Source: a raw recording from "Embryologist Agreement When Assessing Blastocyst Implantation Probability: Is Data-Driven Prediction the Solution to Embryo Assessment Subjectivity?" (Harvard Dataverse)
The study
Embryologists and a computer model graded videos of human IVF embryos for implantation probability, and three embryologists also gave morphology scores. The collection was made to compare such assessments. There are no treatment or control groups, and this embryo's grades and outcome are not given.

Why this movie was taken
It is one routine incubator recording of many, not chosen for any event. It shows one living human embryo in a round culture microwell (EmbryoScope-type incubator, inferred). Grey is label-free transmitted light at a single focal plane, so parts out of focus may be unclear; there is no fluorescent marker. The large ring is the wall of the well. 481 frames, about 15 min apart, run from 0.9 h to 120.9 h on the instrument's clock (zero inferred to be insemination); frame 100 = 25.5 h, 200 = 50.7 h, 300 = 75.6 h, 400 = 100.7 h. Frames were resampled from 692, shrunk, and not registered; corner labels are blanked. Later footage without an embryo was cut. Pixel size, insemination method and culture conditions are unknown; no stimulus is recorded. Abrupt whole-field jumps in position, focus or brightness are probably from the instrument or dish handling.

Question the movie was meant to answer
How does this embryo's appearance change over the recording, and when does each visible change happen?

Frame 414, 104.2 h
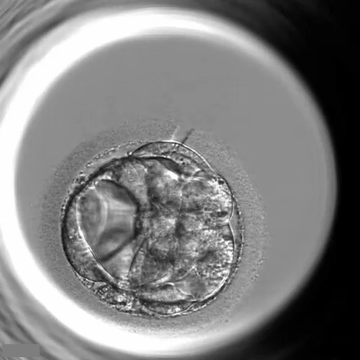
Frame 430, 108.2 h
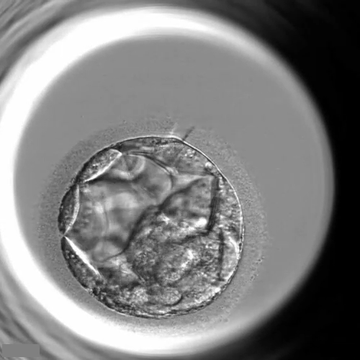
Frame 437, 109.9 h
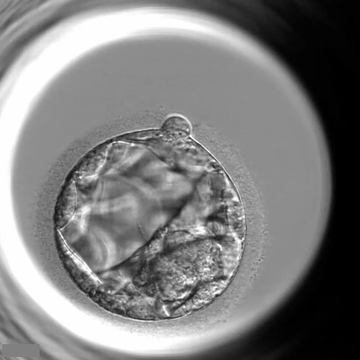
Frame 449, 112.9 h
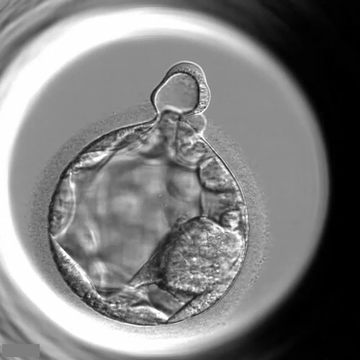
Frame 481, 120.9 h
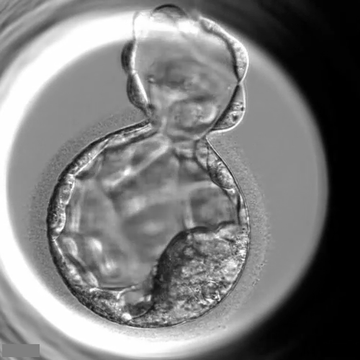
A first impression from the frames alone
Clear blisters cover the probable inner cell mass for under two hours. Frames: at 117.4 h several smooth, clear domes sit on the exposed face and shoulder of the mass, with small particles beside it in the cavity. They are absent at 113.9 h and 120.9 h; the notes place them at 116.9-117.7 h, gone by 118.7 h. Knowledge: cells bleb when the actomyosin cortex tears from the membrane, and blebbing also accompanies apoptosis. Inference: the blisters could be reversible blebs, fluid pockets opened between surface cells by a pressure change, or early death of surface cells. Their disappearance without obvious loss of the mass favours a reversible event. A reversible surface response of the inner cell mass during hatching is not covered by the background.

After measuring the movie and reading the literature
Inner cell mass briefly bulges and blisters
In one hatching human embryo, the probable inner cell mass bulged into the cavity and flattened again over about two and a half hours, and at the peak two or three clear domes sat on its surface in three consecutive pictures; what the domes are was not tested.

Late in hatching, this embryo has a large cavity, a sac of trophectoderm outside the zona, and a granular mass at lower right that is probably the inner cell mass. The first reader saw clear blisters on it for under two hours.

The blisters are real, but briefer and less isolated than described. They are faint in frame 466, clearest in 467, merged in 468 and absent in 469. Three domes are seen in 467; the right-hand one may be a rounded body that had stood on that shoulder for hours, so two are clearly new. They were counted by eye: the one automatic roughness measure tried did not pick them out. A knob at 444-446 and low scallops at 471-473 and 475-478 show that this surface is uneven at other times too.

What the first reader missed is that the domes ride on a larger movement. The front of the mass advances on 5 of 5 tracked rays, from 44-48 px at frame 460 to 70-72 px at 466-468, and is back to 44-46 px at 472. The outer radius inside the zona stays at 98-99 px, so the blastocyst did not collapse. Drift, focus and duplicate frames do not explain it. A single focal plane could, however, place an overlying cell on the outline.

The cause is untested. A strand to the floor is lost at about 465-467 and a lobe of the herniated sac grows between 464 and 466, but the bulge had already begun at 461-463, so neither clearly started it. The best reading of the domes is reversible rounding and blebbing of surface cells, held at slightly under even odds. The smooth face at 469-470 argues against substantial death. Fluid pockets under a thin cell, or trophectoderm in projection, remain open. Human stem-cell blebs typically last about a minute or less, so frames 15 min apart cannot follow one; a dome staying in place would be something slower.

The full event repeats in 0 of 2 comparable movies. YRTF_361 has one smooth dome at 455-457 without a bulge; EDRO_1209 shows none but is poorly resolved; UWCH_1281 ends too early.

The deposit record does not mention this and its paper was not available. The nearest opened paper reports blebbing of mouse inner cell mass cells. What is left as new is one instance, in an intact human embryo, of a reversible bulge with surface domes: familiar cell behaviour, cause undetermined.

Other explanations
1. Fluid pockets under a thin covering layer or cell (about 22%). For: very clear contents, near cell width, one dome apparently in place for two frames. Against: nothing decisive; no optical section.
2. Trophectoderm cells above or below, or rounded or dividing cells, seen in projection (about 20%). For: single focal plane; floor trophectoderm rounds up at 467-468; a round body stood on the shoulder beforehand. Against: the caps follow the outline of the mass and change with it.
3. Early death of surface cells (about 10%). For: particles beside the mass at 465-468. Against: no visible residue in plane, and a smooth face at 469-470. No death marker.
4. Imaging or compression artefact (under 3%): focus, drift and duplicates are clean. The domes have sharp closed rims in successive frames.
Trigger, separate from what the domes are: opening and growth of the herniated sac (about 30% that it contributes). For: the right lobe enlarges and clears between 464 and 466; segmented area about 5,300 to about 7,000 px (approximate). Against: the front is already advancing at 461-463, before the sac's main growth; n = 1.

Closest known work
Nearest: PMC8896887 (opened at passages). Mouse ICM; primitive endoderm precursors bleb more than epiblast in dissociated cells, isolated ICMs and aggregates. Same: blebbing at a free ICM surface. Differs: mouse, isolated tissue, lineage known. Left as new: a brief bulge of the mass with surface domes at its peak in one intact hatching human blastocyst.
PMC6414319 (opened at passages): dynamic and apoptotic blebs of plated human ES cells; typically about a minute or less, though some apoptotic ones were not retracted. No embryo.
PMC10366360 (opened at passages): human cytoplasmic strings with moving vesicles; may cover the strand and particles, not the domes.
PMC9366165 (opened at passages): strings between ICM and trophectoderm and outcome; no blebs found with the words searched.
PMC13059644 (opened at passages): ICM and trophectoderm fragmentation and collapse; in the passages read, fragments rather than reversible domes.
PMC11906357 (abstract only): mouse primitive endoderm cells form actin protrusions and migrate to the cavity surface.

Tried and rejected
First outline tracer failed on a code error; its repaired form sits several pixels outside the edge in places and varies widely at 440-458, so the kymograph track replaced it. That track drifts inside the mass on rays 245 and 255 after about 475, and 255 is unreliable before 452; those parts are not used. Unconstrained edge tracking jumped to out-of-focus trophectoderm. Outline roughness did not separate dome frames (2.15, 2.48, 1.79 at 466-468; up to 3.8 elsewhere), so no automatic measure confirms the domes and they are counted by eye. The cavity sharpness rise (4-5 to 8-10 at 465-468) mainly reflects the mass entering the window. Sac area after 467 is contaminated by the bright well ring. Whole-embryo collapse was rejected as trigger.

